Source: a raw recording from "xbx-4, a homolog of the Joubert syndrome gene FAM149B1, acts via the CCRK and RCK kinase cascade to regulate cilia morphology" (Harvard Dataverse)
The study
The authors film GFP-tagged XBX-4, the worm homolog of the Joubert syndrome protein FAM149B1, in sensory cilia of live wild-type worms and dyf-18 mutants (DYF-18 is the worm CCRK kinase), and make kymographs to measure particle velocities.

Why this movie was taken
It is one of many recordings of amphid, phasmid and AWA cilia. All were deposited, including ones filed as not moving or discarded, so particle movement should not be assumed. This one shows the head of a wild-type worm at the amphid cilia. Grey is GFP::XBX-4 (488 nm), expressed from the xbx-4 promoter (promoter and tag order inferred from the file name); dendrites and tissue autofluorescence may also appear. Single plane, full field 512 x 512 px, 0.133 µm per pixel; 402 frames, 0.301 s apart, 0 to 120.6 s. No stimulus is recorded; age, immobilisation and body orientation are unknown. Lightly smoothed, fixed contrast with gamma 0.5, no bleach correction; the brightest spots may clip. The stack was probably motion-aligned before deposit, so shifting black edges and whole-image jumps or rotations can be artefacts.

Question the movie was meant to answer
Where is GFP::XBX-4 in wild-type amphid cilia, and does any of it move along them, in which direction and how fast?

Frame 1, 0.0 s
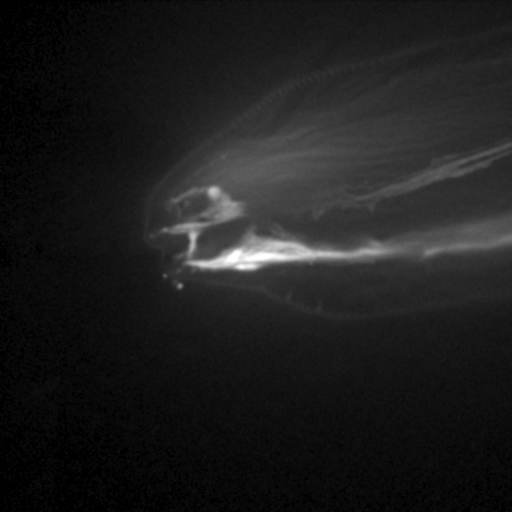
The amphid is the worm's main chemosensory organ: sensory neurons on each side of the head send dendrites to the nose, where each ends in cilia. Channel cilia run in a bundle to a pore open to the outside, while wing neurons such as AWA end within the sheath glia. Cilia cannot make protein, so in channel cilia kinesin-2 motors carry intraflagellar transport (IFT) trains to the tip and dynein returns them, typically at around a micron per second. XBX-4 is related to a Joubert syndrome protein, and the comparison with dyf-18 mutants suggests a link to the CCRK kinase pathway that tunes cilia and IFT. The test is whether XBX-4 rides these trains or stays put.

In this wild-type head, with the nose at the left, GFP::XBX-4 is abundant in a strand that enters from the posterior as a probable dendrite bundle and brightens into a spindle behind the nose. The spindle spans some 17 µm, too long for channel cilia alone, so it probably combines dendritic endings, ciliary bases and cilia, perhaps with wing cilia spreading from its edge. Weaker processes nearer the tip may belong to the other amphid or to labial or cephalic neurons. Individual cilia are not resolved, and one frame cannot reveal transport.

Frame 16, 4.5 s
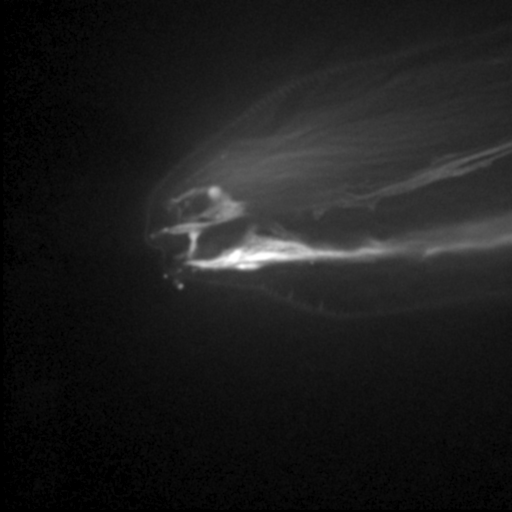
The amphid endings hold their XBX-4 in a steady arrangement over these 4.5 s, with no convincing directed particle movement. The brightest patches toward the front of the spindle, the fine branches along its edge and the rounded accumulation in the neighbouring process all keep their places and approximate brightness. An IFT train at about a micron per second would cover roughly 4 to 5 µm in this time, so these large accumulations are not themselves travelling as trains.

They more likely represent a retained pool, perhaps at ciliary bases or dendritic endings, or many overlapping cilia whose combined signal looks constant. Stable patches do not mean immobile molecules: XBX-4 could exchange by diffusion, or a small fraction could ride trains too faint to stand out against this dense bundle. The whole image, body outline included, jumps by about 0.2 µm at the very end together with the image border, so that shift comes from stack alignment and reports neither tissue movement nor transport.

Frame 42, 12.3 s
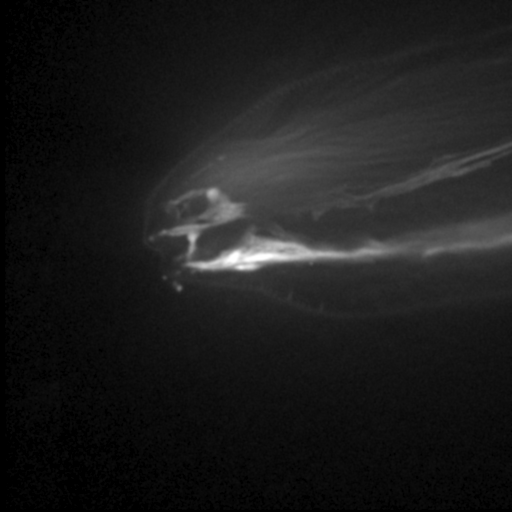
Amphid endings keep the same XBX-4 distribution for another 7.8 s, but a small fraction now moves. In the tapered front of the spindle, a faint particle runs toward the nose at about 0.55 to 0.6 µm/s, passing its middle near 7.5 s. Travel toward the ciliary tip is anterograde, the kinesin-2 direction. The speed is below the 0.75 to 0.8 µm/s usual for IFT in worm middle segments and near the 0.5 µm/s reported for kinesin-II working alone [PMC3112216], although cilia tilted out of the plane would look slower than they are. The particle marks the tapered front as probable cilia with their tips forward.

The brightest patches, the fan along the spindle's edge and the narrow dendritic strand behind it stay in place with similar brightness, so most XBX-4 remains a standing pool. The nose endings, the spindle and the body tissue all creep together by about 0.2 µm, slightly forward. That shared shift is slow head drift between alignment steps and not transport within cilia, and the small puncta near the tip give no sign of travelling along a process.

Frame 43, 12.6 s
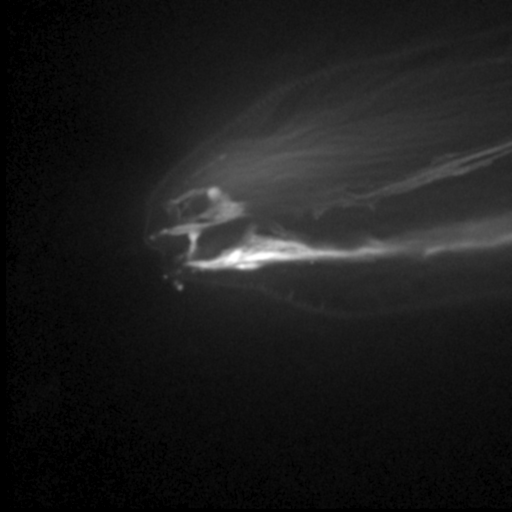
Amphid endings keep their XBX-4 pool unchanged over this single 0.3 s interval: the bright patches in the front of the spindle, the fan along its edge and the strand behind it hold their shape and relative brightness. A particle at 0.5 to 1 µm/s would advance only 0.15 to 0.3 µm in this time, scarcely more than the blur of the microscope, so the interval can neither reveal nor exclude transport within the crowded bundle.

The head tissue itself does not visibly move. The spindle, the nose endings, the opposite strand and the body wall all shift by the same 0.1 to 0.2 µm, and the image border jumps with them, so the step comes from stack alignment. Once that common shift is allowed for, neither the body wall nor the neurons change more than in any quiet interval, leaving no sign of a muscle twitch or focal change and no XBX-4 travelling along cilia.

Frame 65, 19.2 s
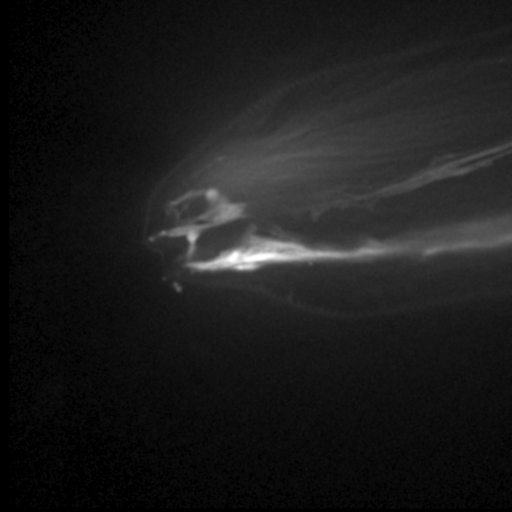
The amphid endings still hold XBX-4 in the same standing pattern after another 6.6 s, long enough for a typical IFT train to cover most of a channel cilium. The bright patches at the front of the spindle, the fan along its edge and the strand behind it neither advance nor empty. No tip-directed particle stands out in the tapered front this time. From about 17 s a faint spot there instead seems to drift away from the tip at roughly 0.6 µm/s. It could be XBX-4 returning with dynein, but that is slower than the 1.1 to 1.35 µm/s reported for worm retrograde IFT [PMC3112216], and slow focal drift could mimic it.

The most noticeable change is in the small puncta near the nose: the brightest one goes from nearly round to elongated, as its dimmer neighbour becomes more distinct. This is probably a slight change in focus or tilt of two closely spaced endings rather than XBX-4 being delivered. The rounded accumulation and neighbouring processes creep together with the rest of the head by about 0.2 µm, and no punctum makes a sustained run along a process.

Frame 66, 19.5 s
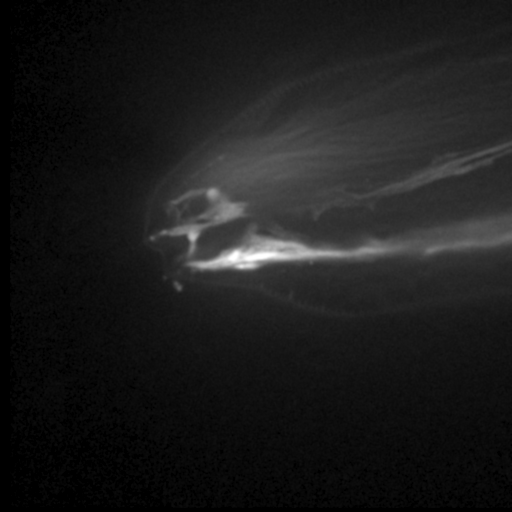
Amphid endings keep the same XBX-4 pool across this 0.3 s step. The bright front patches, the fan along the spindle's edge and the dendritic strand behind it hold their shape and relative brightness. A particle moving at 0.5 to 1 µm/s would advance only 0.15 to 0.3 µm, so the interval cannot test for transport in this crowded bundle.

The spindle, the rounded accumulation, the opposite strand and the body wall all shift together by roughly 0.1 to 0.2 µm. Motors working in separate cilia would not move them in such unison, and the image border jumps by the same amount, so this is stack alignment. With that common shift allowed for, the body wall and the strands are unchanged; only the nose endings differ very slightly, as a small focal drift would produce. The punctum that elongated at 19.2 s remains elongated, with no sign of XBX-4 leaving it.

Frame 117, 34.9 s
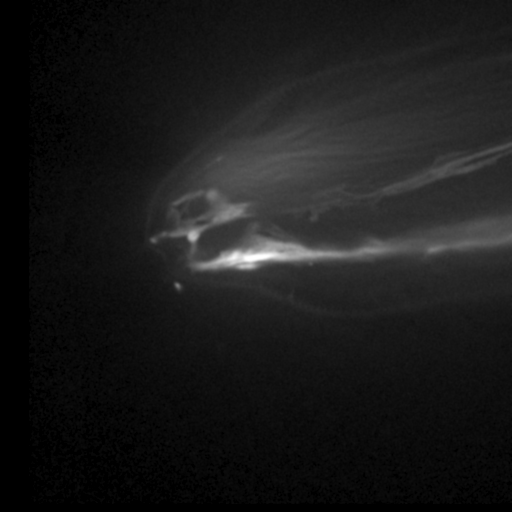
The amphid endings keep their standing XBX-4 pool for another 15.4 s, while a few faint particles again run toward the ciliary tips. In the tapered front of the spindle, tip-directed particles pass near 24 and 26 s at about 0.4 to 0.65 µm/s, which fits XBX-4 carried outward by kinesin-2 rather than diffusing. The bright front patches, the fan and the dendritic strand neither advance nor empty, so this traffic is a small part of the total.

The thin process linking the spindle's front to the neighbouring endings changes gradually. Its funnel-shaped junction becomes a compact, brighter bead while the stalk below fades. XBX-4 could be gathering in a local swelling, but the bead stays at the junction and no particle is seen feeding it. A slow tilt or focal change is more likely, because elsewhere the rounded accumulation dims, the loop of processes beside it becomes clearer, and a faint punctum near the nose disappears. The image border has shifted by about 2.6 µm while the head stays nearly aligned, consistent with correction of substantial head drift, which could easily bring different depths into focus.

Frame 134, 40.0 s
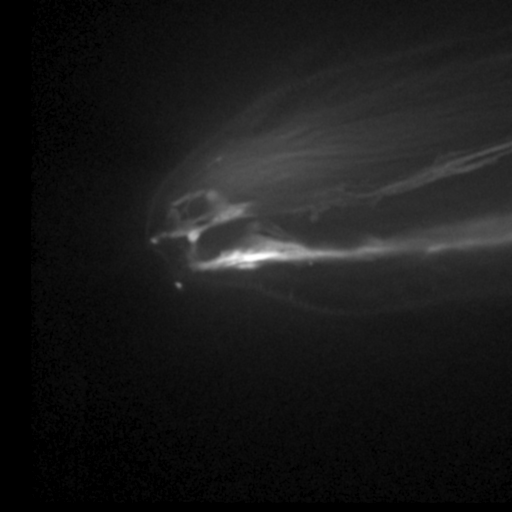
The amphid endings keep their standing XBX-4 pool over these 5.1 s, with another particle running toward the ciliary tips near 38 s at about 0.55 µm/s in the tapered front of the spindle. The bright front patches, the fan and the dendritic strand neither advance nor empty. A small punctum just beside the dendritic strand, behind the spindle, lies outside the crowded bundle and also stays in place. It is therefore not being carried at IFT speed, though whether it belongs to a dendrite or another process is unclear.

The bead between the spindle and the neighbouring endings remains at its junction without clear growth, so there is no sign of continuing XBX-4 delivery there. This fits the earlier reading of a tilt or focal change, but a stable local swelling remains possible. The nose puncta and the spindle's front shift together by only about 0.1 to 0.2 µm at the very end, in step with the image border, so that displacement is stack alignment and not transport.

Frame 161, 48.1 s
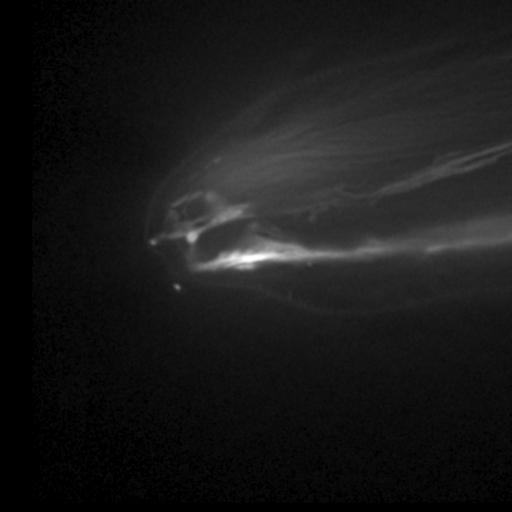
The amphid endings keep the same standing XBX-4 pool for another 8.1 s, enough for a typical IFT train to travel roughly the length of a channel cilium. The bright front patches, the short streak along the spindle's outer edge and the dendritic strand neither advance nor empty. The small punctum beside the strand also remains at its site, now for at least 13 s with the previous interval, so it is more likely a fixed deposit or a small side structure than moving cargo.

The bead at the junction with the neighbouring endings neither grows nor sends out a visible particle, which further weakens the idea of continuing XBX-4 delivery there. The bead and nose puncta shift together by nearly 0.2 µm while the posterior strand barely moves, suggesting a slight bend or rotation of the head. The finest branches of the fan blur a little, and the tapered front of the spindle, where particles were seen earlier, dims, probably from a focal change. That defocus can explain why no single tip-directed particle stands out here, so a pause in transport should not be inferred.

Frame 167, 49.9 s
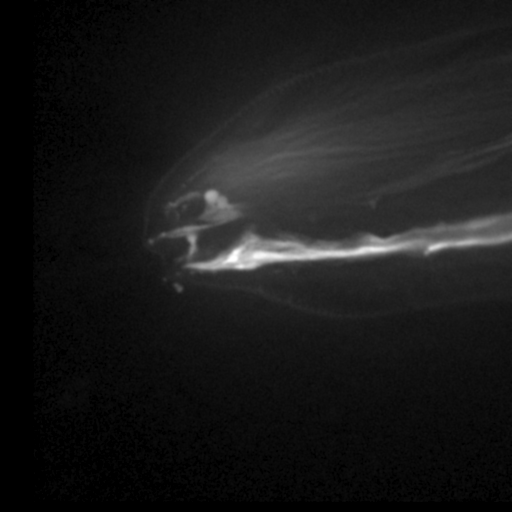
The amphid has not redistributed its XBX-4. Instead, a different depth of the head comes into focus just after 48.1 s, more than half of the change within a single 0.3 s step and the rest by 49.9 s. The dendritic strand brightens over more than 20 µm at once, slanting bundles stand out in the spindle's front, the rounded accumulation returns, and the opposite strand dims. A typical IFT train would move only about 0.3 µm in that first step, and diffusion could not fill the strand so fast. Since body outlines also sharpen with little sideways shift, the cause is probably a refocus or a small roll or twitch of the head.

The compact bead at the spindle's junction opens into a funnel and stalk, as at the start of the movie, so it was probably a matter of depth, not the stable swelling I had left open. The small punctum beside the strand also disappears, probably out of focus.

Over the following 1.5 s, the newly visible patches hold their places while the opposite strand fades slightly further. The interval is too short, and the depth still too unsettled, to judge directed XBX-4 movement.

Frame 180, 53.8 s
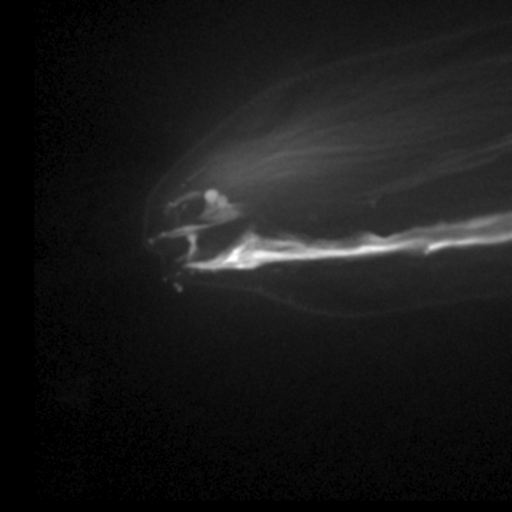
The amphid neurons hold most XBX-4 in the arrangement exposed by the refocus after 48.1 s, while faint particles creep toward the ciliary tips over these 3.9 s. In the tapered front of the spindle, the rear part of this traffic is slow, about 0.3 to 0.4 µm/s, as expected if XBX-4 passes the ciliary base more slowly than the shaft; in other worm cilia, IFT motors also speed up after leaving the transition zone [PMC11043347]. The slanting bundles, the funnel and stalk, and the rounded accumulation neither advance nor empty. This second depth of the head therefore also shows a standing pool with a small moving fraction.

The strand behind the spindle offers a useful landmark, a bright streak with an abrupt front end that keeps its place. The end lay at the same site, only fainter, before the depth changed, so a fixed boundary or local enrichment is likelier than a process simply leaving the focal plane, and it is not the leading edge of moving cargo. Near the nose, the elongated punctum separates slightly better into two spots, probably through a small focal change, because neither spot travels along a process.

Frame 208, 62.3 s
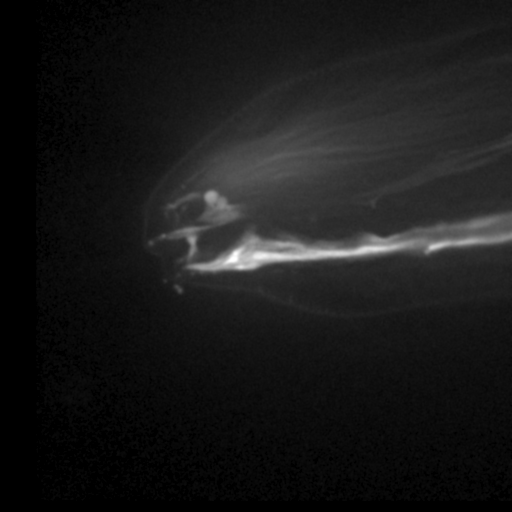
The amphid neurons keep the same standing XBX-4 pool for another 8.5 s, and weak traffic toward the ciliary tips continues through the tapered front of the spindle. One particle that starts near 58 s is still running forward at about 0.5 µm/s as the interval ends. The slanting bundles, the funnel and stalk, and the rounded accumulation neither advance nor empty, so the moving fraction adds little to what is seen. The streak behind the spindle keeps its abrupt front end in place, now for over 12 s with the previous interval, so it is not the leading edge of cargo moving at IFT speed.

The endings nearest the nose tip shift by about 0.2 µm while the spindle moves about half as far and the posterior strand hardly at all, and a faint fork by the opposite strand becomes slightly clearer. A small tilt of the head or a focal change probably explains both, since neither involves a spot travelling along a process.

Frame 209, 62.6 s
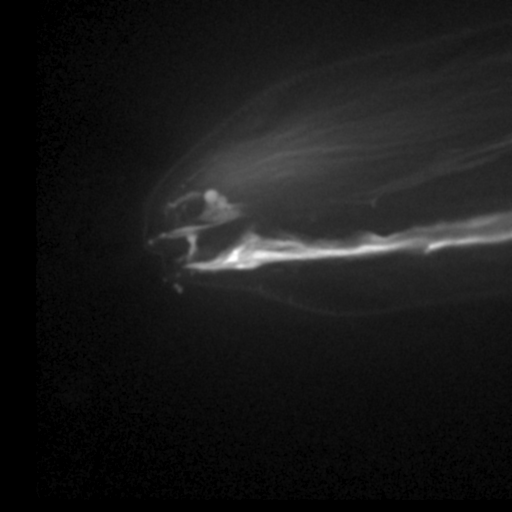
The amphid neurons keep their standing XBX-4 pool over this single 0.3 s step. The slanting bundles at the spindle's front, the funnel and stalk, and the abrupt end of the streak behind the spindle all hold their places and relative brightness. A particle moving at 0.5 to 1 µm/s would advance only 0.15 to 0.3 µm in this time, so the step cannot test for transport in the overlapping cilia.

The nose endings, the spindle, the opposite strand and the body wall all shift sideways by the same 0.1 µm or so, in step with the image border. That is stack alignment. Once the common shift is allowed for, the body outline and the striations of the neighbouring tissue are unchanged, so there is no sign of a twitch or tilt of the head and none of XBX-4 moving along cilia.

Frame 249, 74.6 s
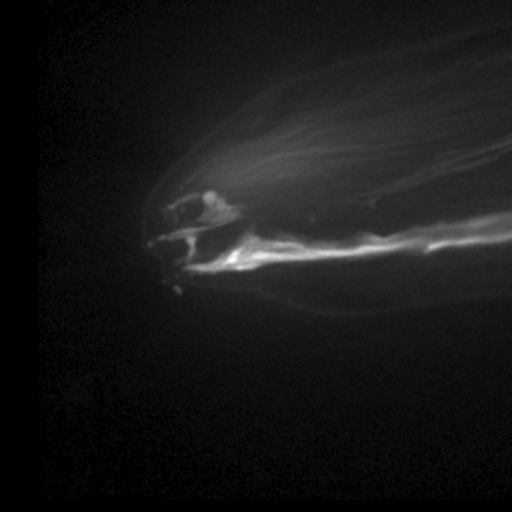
The amphid neurons keep their standing XBX-4 pool for another 12 s, with traffic toward the ciliary tips clearly outweighing any return. In the tapered front of the spindle, one particle is already running forward at about 0.5 µm/s as the interval opens, and another passes near 68 s at about 0.75 µm/s, close to normal IFT in worm middle segments [PMC3112216]. The slanting bundles and the funnel and stalk neither advance nor empty. The streak behind the spindle has now kept its abrupt front end in place for about 25 s, so it is a fixed feature even on a timescale much slower than IFT.

A dim spot between the spindle and the opposite strand gradually becomes clearer without changing place. It more likely comes into focus than arrives as cargo, and because it lies apart from any visible process, it could be autofluorescence rather than XBX-4. The rounded accumulation and the nose puncta dim slightly and the endings shift by about 0.2 µm, which fits slow tilt or focal drift with photobleaching better than XBX-4 being exported.

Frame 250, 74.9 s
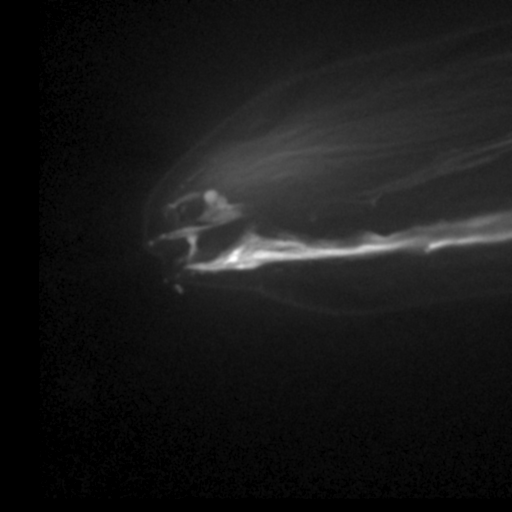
The amphid neurons keep their standing XBX-4 pool over this 0.3 s step, and the head around them does not visibly move. The neurons, the body outline and the body-wall striations, probably muscle, all shift by the same 0.1 to 0.2 µm in step with the image border, which identifies stack alignment. With that common shift allowed for, none of them changes more than in any quiet interval, and the streak behind the spindle keeps its abrupt front end in place.

The dim spot between the spindle and the opposite strand stays at its site with the same average brightness just before and just after the step, so it neither fades nor delivers material. A particle moving at 0.5 to 1 µm/s would advance only 0.15 to 0.3 µm here, so transport along the cilia cannot be tested over this step.

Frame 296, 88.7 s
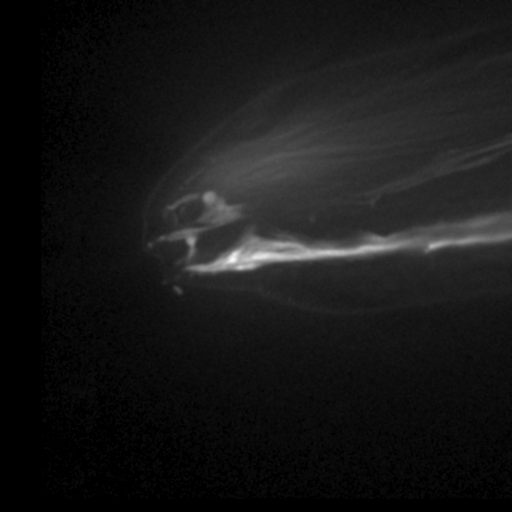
The amphid neurons keep their standing XBX-4 pool for another 13.8 s while particles continue toward the ciliary tips. In the tapered front of the spindle, a clear one passes near 82 s at about 0.5 µm/s, and the traffic as a whole is biased toward the nose. No return traffic is convincing, perhaps because retrograde particles carry less XBX-4. The slanting bundles, the funnel and stalk, and the neighbouring endings neither advance nor empty. The streak behind the spindle has now kept its abrupt front end in place for about 39 s, which points to stable anatomy or long-lived retention there, although individual molecules could still exchange.

The dim spot between the spindle and the opposite strand becomes slightly clearer at the same site. The fine fork by the opposite strand also becomes clearer, while the smaller lobe beside the rounded accumulation softens. With the nose endings shifting together by only about 0.2 µm, slow tilt or focal drift explains these changes better than XBX-4 transport.

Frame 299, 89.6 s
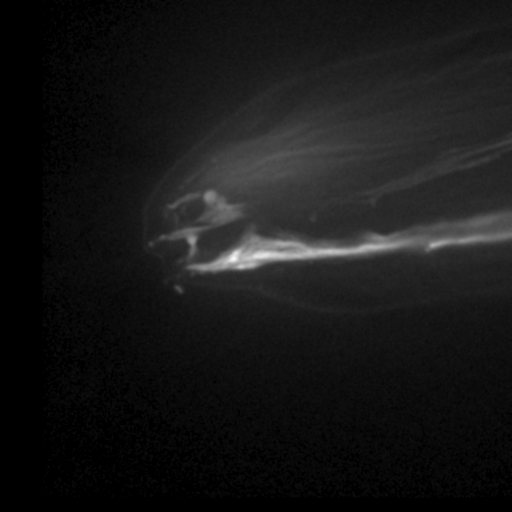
The amphid neurons keep their standing XBX-4 pool over these 0.9 s. A typical IFT train would advance about 0.9 µm, enough to see if a bright patch were moving as a unit. Yet the slanting bundles at the spindle's front, the funnel and stalk, and the abrupt end of the streak behind the spindle stay within about 0.2 µm of their places, with similar brightness. That again fits retained or steadily exchanging protein, while the weak tip-directed particles cannot be followed over so short a time.

The nose puncta, the rounded accumulation, the dim spot beside the spindle and the body wall all shift backward together by roughly 0.2 µm, after a jump one way, back and forward again that the image border repeats exactly. Stack alignment accounts for it, and nothing is left over that would show head movement or a spot travelling along a process.

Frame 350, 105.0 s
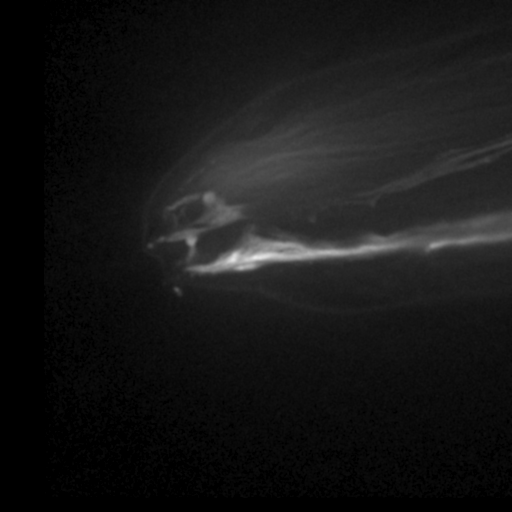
The amphid neurons keep their standing XBX-4 pool for another 15.4 s, and some of the clearest particles yet run toward the ciliary tips. In the tapered front of the spindle they pass near 92 to 93 s and 99 s at about 0.4 to 0.55 µm/s, one of them covering well over half of the cilium-length front. A weaker streak near 102 to 104 s may return at about 0.9 µm/s, but it barely stands out. The slanting bundles and the funnel and stalk neither advance nor empty, and the streak behind the spindle has kept its abrupt front end in place for about 55 s. The spindle dims gradually without material appearing elsewhere, more like photobleaching with slight defocus than export.

Near the nose, the rounded accumulation gradually loses its sharp edge while the loop of processes beside it becomes clearer, and the fork by the opposite strand also sharpens. This resembles the slow depth change seen by 34.9 s. The dim spot beside the spindle now looks like a small hook near a faint extension of that strand, so it may be part of a process, making my autofluorescence suggestion less secure.

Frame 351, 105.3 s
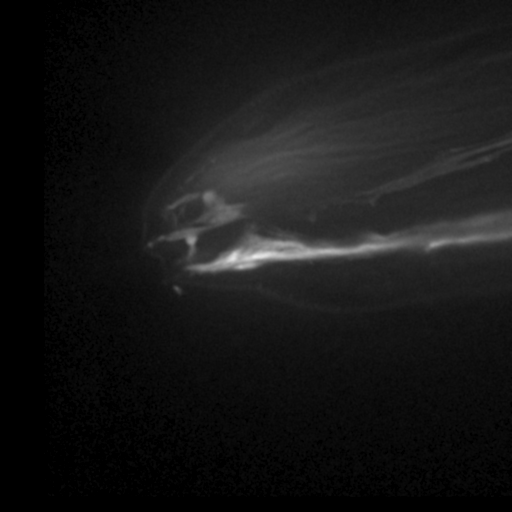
The amphid neurons keep their standing XBX-4 pool over this 0.3 s step, and the head around them shows no sign of a twitch or roll. The slanting bundles at the spindle's front, the funnel and stalk, and the abrupt end of the streak behind the spindle keep their shape and relative brightness. A particle moving at 0.5 to 1 µm/s would advance only 0.15 to 0.3 µm, so the step cannot test for transport.

The neurons, the body-wall striations and the opposite strand shift together by about 0.1 µm, exactly with the image border, so the movement is stack alignment. Once that is allowed for, the striations do not change their pattern and the small hook beside the spindle keeps its brightness, leaving no evidence of a change of depth or of XBX-4 leaving the hook.

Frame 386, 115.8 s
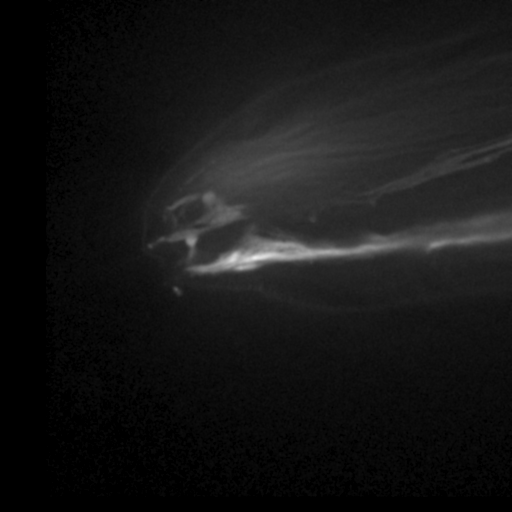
The amphid neurons keep their standing XBX-4 pool for another 10.5 s, while the strongest single particle of the movie so far runs toward the ciliary tips. Near 107 s it moves forward through the tapered front of the spindle at about 0.45 to 0.55 µm/s, and a fainter one follows near 113 s at about 0.65 µm/s. Its steady run in one direction over several micrometres is hard to explain by diffusion and fits transport by kinesin-2, at a speed closer to kinesin-II alone than to a full train [PMC3112216]. The slanting bundles and the funnel and stalk neither advance nor empty, and the streak behind the spindle has now kept its abrupt front end in place for about 66 s, so retention or balanced exchange still describes most of the protein.

The small hook beside the spindle stays visible at the same site, along with the faint extension of the opposite strand that reaches toward it. Their persistence together keeps open the idea that the hook belongs to a fine process, though a continuous connection is not resolved. The neurons shift by only about 0.2 µm, so slow drift in position or depth is more likely than XBX-4 delivery.

